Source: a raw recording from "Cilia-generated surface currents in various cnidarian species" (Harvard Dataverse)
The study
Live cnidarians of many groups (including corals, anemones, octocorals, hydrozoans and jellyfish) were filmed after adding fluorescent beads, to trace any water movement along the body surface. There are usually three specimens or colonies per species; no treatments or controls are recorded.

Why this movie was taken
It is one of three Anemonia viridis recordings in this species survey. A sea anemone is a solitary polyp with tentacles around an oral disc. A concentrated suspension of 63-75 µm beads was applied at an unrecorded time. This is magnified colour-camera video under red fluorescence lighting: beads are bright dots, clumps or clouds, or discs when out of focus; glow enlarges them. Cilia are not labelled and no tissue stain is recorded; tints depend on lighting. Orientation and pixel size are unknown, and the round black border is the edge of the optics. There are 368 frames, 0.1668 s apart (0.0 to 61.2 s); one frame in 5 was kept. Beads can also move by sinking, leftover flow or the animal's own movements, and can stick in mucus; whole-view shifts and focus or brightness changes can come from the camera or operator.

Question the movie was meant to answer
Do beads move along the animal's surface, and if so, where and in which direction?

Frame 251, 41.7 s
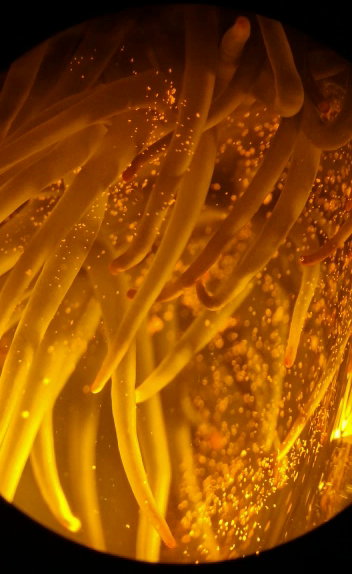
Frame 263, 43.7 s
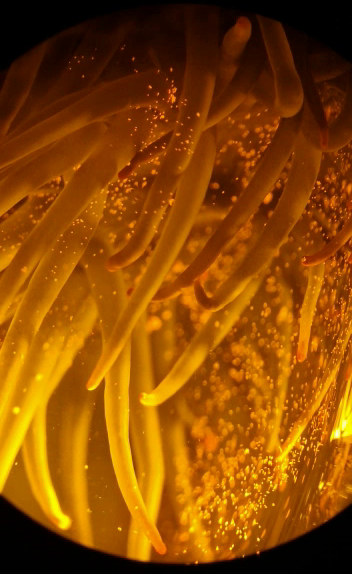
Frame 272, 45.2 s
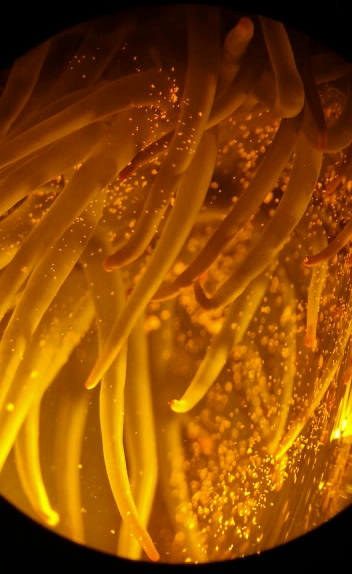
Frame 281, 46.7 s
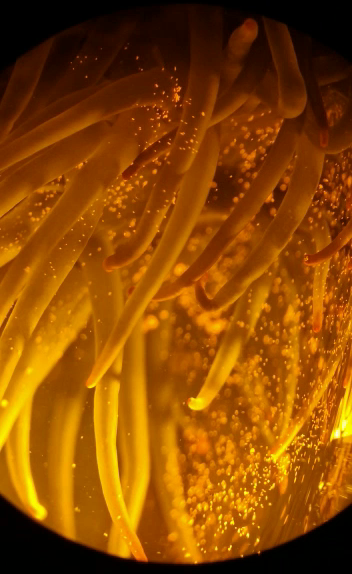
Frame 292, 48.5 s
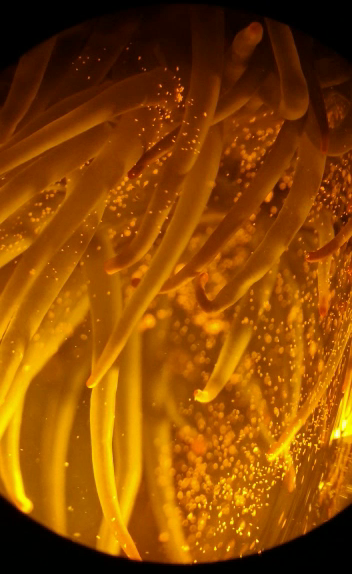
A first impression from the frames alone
Baseward bead drift that starts as a column over one tentacle and later becomes a broad band. Seen: from about 42 s to about 50 s, blurred beads form a narrow beaded column that overlies the blurred shaft and shifts sideways with it; by about 54-61 s beads occupy a much broader band on both sides. The earlier notes measured movement toward the tentacle bases, fastest near the shaft. Established: in other anemones tentacle cilia are often described as beating tipward, so baseward movement next to a tentacle would be unexpected if surface driven. Inference: a change from shaft-associated to broad could mean a boundary layer moving with the tentacle that later mixes outward, or just cloud dispersal seen in projection. It is the best candidate for directed transport in this movie but is not proven.

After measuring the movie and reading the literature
Bead drift beside a tentacle, probably bulk water
Beads beside one out-of-focus anemone tentacle drift toward the presumed tentacle bases, but the moving stream did not follow the tentacle when it swung back and the same bead cloud had earlier moved the opposite way, so slow, changing bulk water motion is more likely than transport by the tentacle's surface, although depth and cilia were not tested.

Untested first: ciliary arrest and bead depth could not be examined, so the cause of this drift is inferred. It is one event in one movie.

Beads beside the blurred Anemonia viridis shaft do drift toward the top of the image, taken as the tentacle bases. Median speed in the shaft zone rose from 0.3 px/s at frame 208 to 4.4 at frame 280 and then stayed at 3-4. The camera was steady. Speed fell from about 4 px/s near the shaft to about 1 at 60-100 px. That part of the observation holds.

Whether the stream belongs to the tentacle depends on which swing is examined. While the shaft swung left (frames 228-298) the fast core also moved left, and its slope on shaft position, 0.40 with a range of -0.09 to 1.42, excludes neither a fixed nor an attached stream. In the return swing (313-368) the slope was -0.05, range -0.59 to 0.56, and in frames 335-368 all 17 tracks within 12 px moved left while the shaft moved right. Over the whole event the slope is 0.37, range 0.13 to 0.95: partial following, which I did not see in my first, later-only test. An attached boundary layer should have returned with the shaft. The broad late band is mostly the shaft swinging back over beads still drifting left; 64 of 64 late tracks slid left relative to it, and beads were never densest on it.

The same cloud also reversed. It moved tipward at 6.8 px/s in the first four seconds, was almost still by 12-16 s and moved baseward after about 40 s. This fits water settling and stirred by tentacles better than steady cilia. A hooked tentacle swings and withdraws during the event, but the drift began earlier.

Against this reading: speed still depends on distance after blur is controlled (partial 0.46), beads are scarce left of the shaft early on, and the lower cloud later turned tipward. Projection could produce the apparent tentacle association, since bead depth is unknown and blur covaries with distance. Keeping one frame in five does not explain it, because beads move under 1 px per kept frame.

In the other two specimens, outward-moving tracks outnumbered inward ones in all eight quarters, a weak negative. The source paper, PMC13111671, reports no surface-associated flow in Anemonia. I find bulk drift more likely (0.75) than ciliary transport (0.10). Nothing biologically new remains beyond a description of one transient drift.

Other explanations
(a) Entrainment by moving tentacles, a possible contributor within the main explanation, about 0.3. For: the hooked tentacle swings right from about frame 263 and then withdraws upward as the drift strengthens (seen by eye); the shaft itself began moving left near frame 240. Against: drift was already -1.4 px/s at frame 232; withdrawal of a tentacle at frames 1-60 went with tipward, decaying bead motion. Automated tip tracking failed, so no speed test.

(b) Baseward ciliary boundary layer on the shaft, about 0.10. For: distance-dependent speed; core slope in the leftward swing is compatible with 1; beads within 4 px fastest in four of seven windows. Against: return swing slope excludes 1; the shaft zone itself moved tipward earlier (+1.1 to +1.7 px/s, 8-12 tracks; some could be tissue features); fastest beads lie off the shaft in three windows; source paper reports no surface flow in Anemonia.

(c) Depth gradient in a broad flow, likely part of the speed profile; about 0.1 as all of it. Blurrier beads are faster (Spearman 0.51; partial correlation of signed velocity with blur after distance -0.36), and blur falls with distance (-0.43).

(d) Sinking or floating: cannot easily reverse one cloud; about 0.03.

(e) Camera movement: excluded as the cause, at most 0.3 px.

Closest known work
PMC13111671 (opened): the source paper, same species and data. Same: no surface-associated flow in Anemonia; Exaiptasia and Aiptasiogeton have stellar currents over disc and tentacles. Different: no per-movie velocity profile and no mention of this transient drift in the passages read. Left as new: only a description of one transient drift, not a new biological flow.
PMC13319206 (not opened; search opening only): black corals with beating epidermal cilia, flow measured by velocimetry.
Four searches on anemone tentacle cilia and flow returned nothing relevant. The tipward beat of anemone tentacle cilia is the first reader's statement, untested here.

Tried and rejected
My first core-position test used only frames after 268 and gave slope 0.07; adding frames 228-268 gave 0.37-0.47, so the 'lab-fixed throughout' claim is withdrawn. Lab position and shaft distance predict speed equally (cross-validated R2 0.443 and 0.448). Template tracking of the hooked tip slipped off and was discarded. Large-blur tracking had only 1-3 tracks in some near-shaft bins. A check crashed after the core test; its remaining parts were rerun in a check. Whole-field arrows on left tentacles include tissue features and were not used. No pixel size, so speeds stay in px/s.

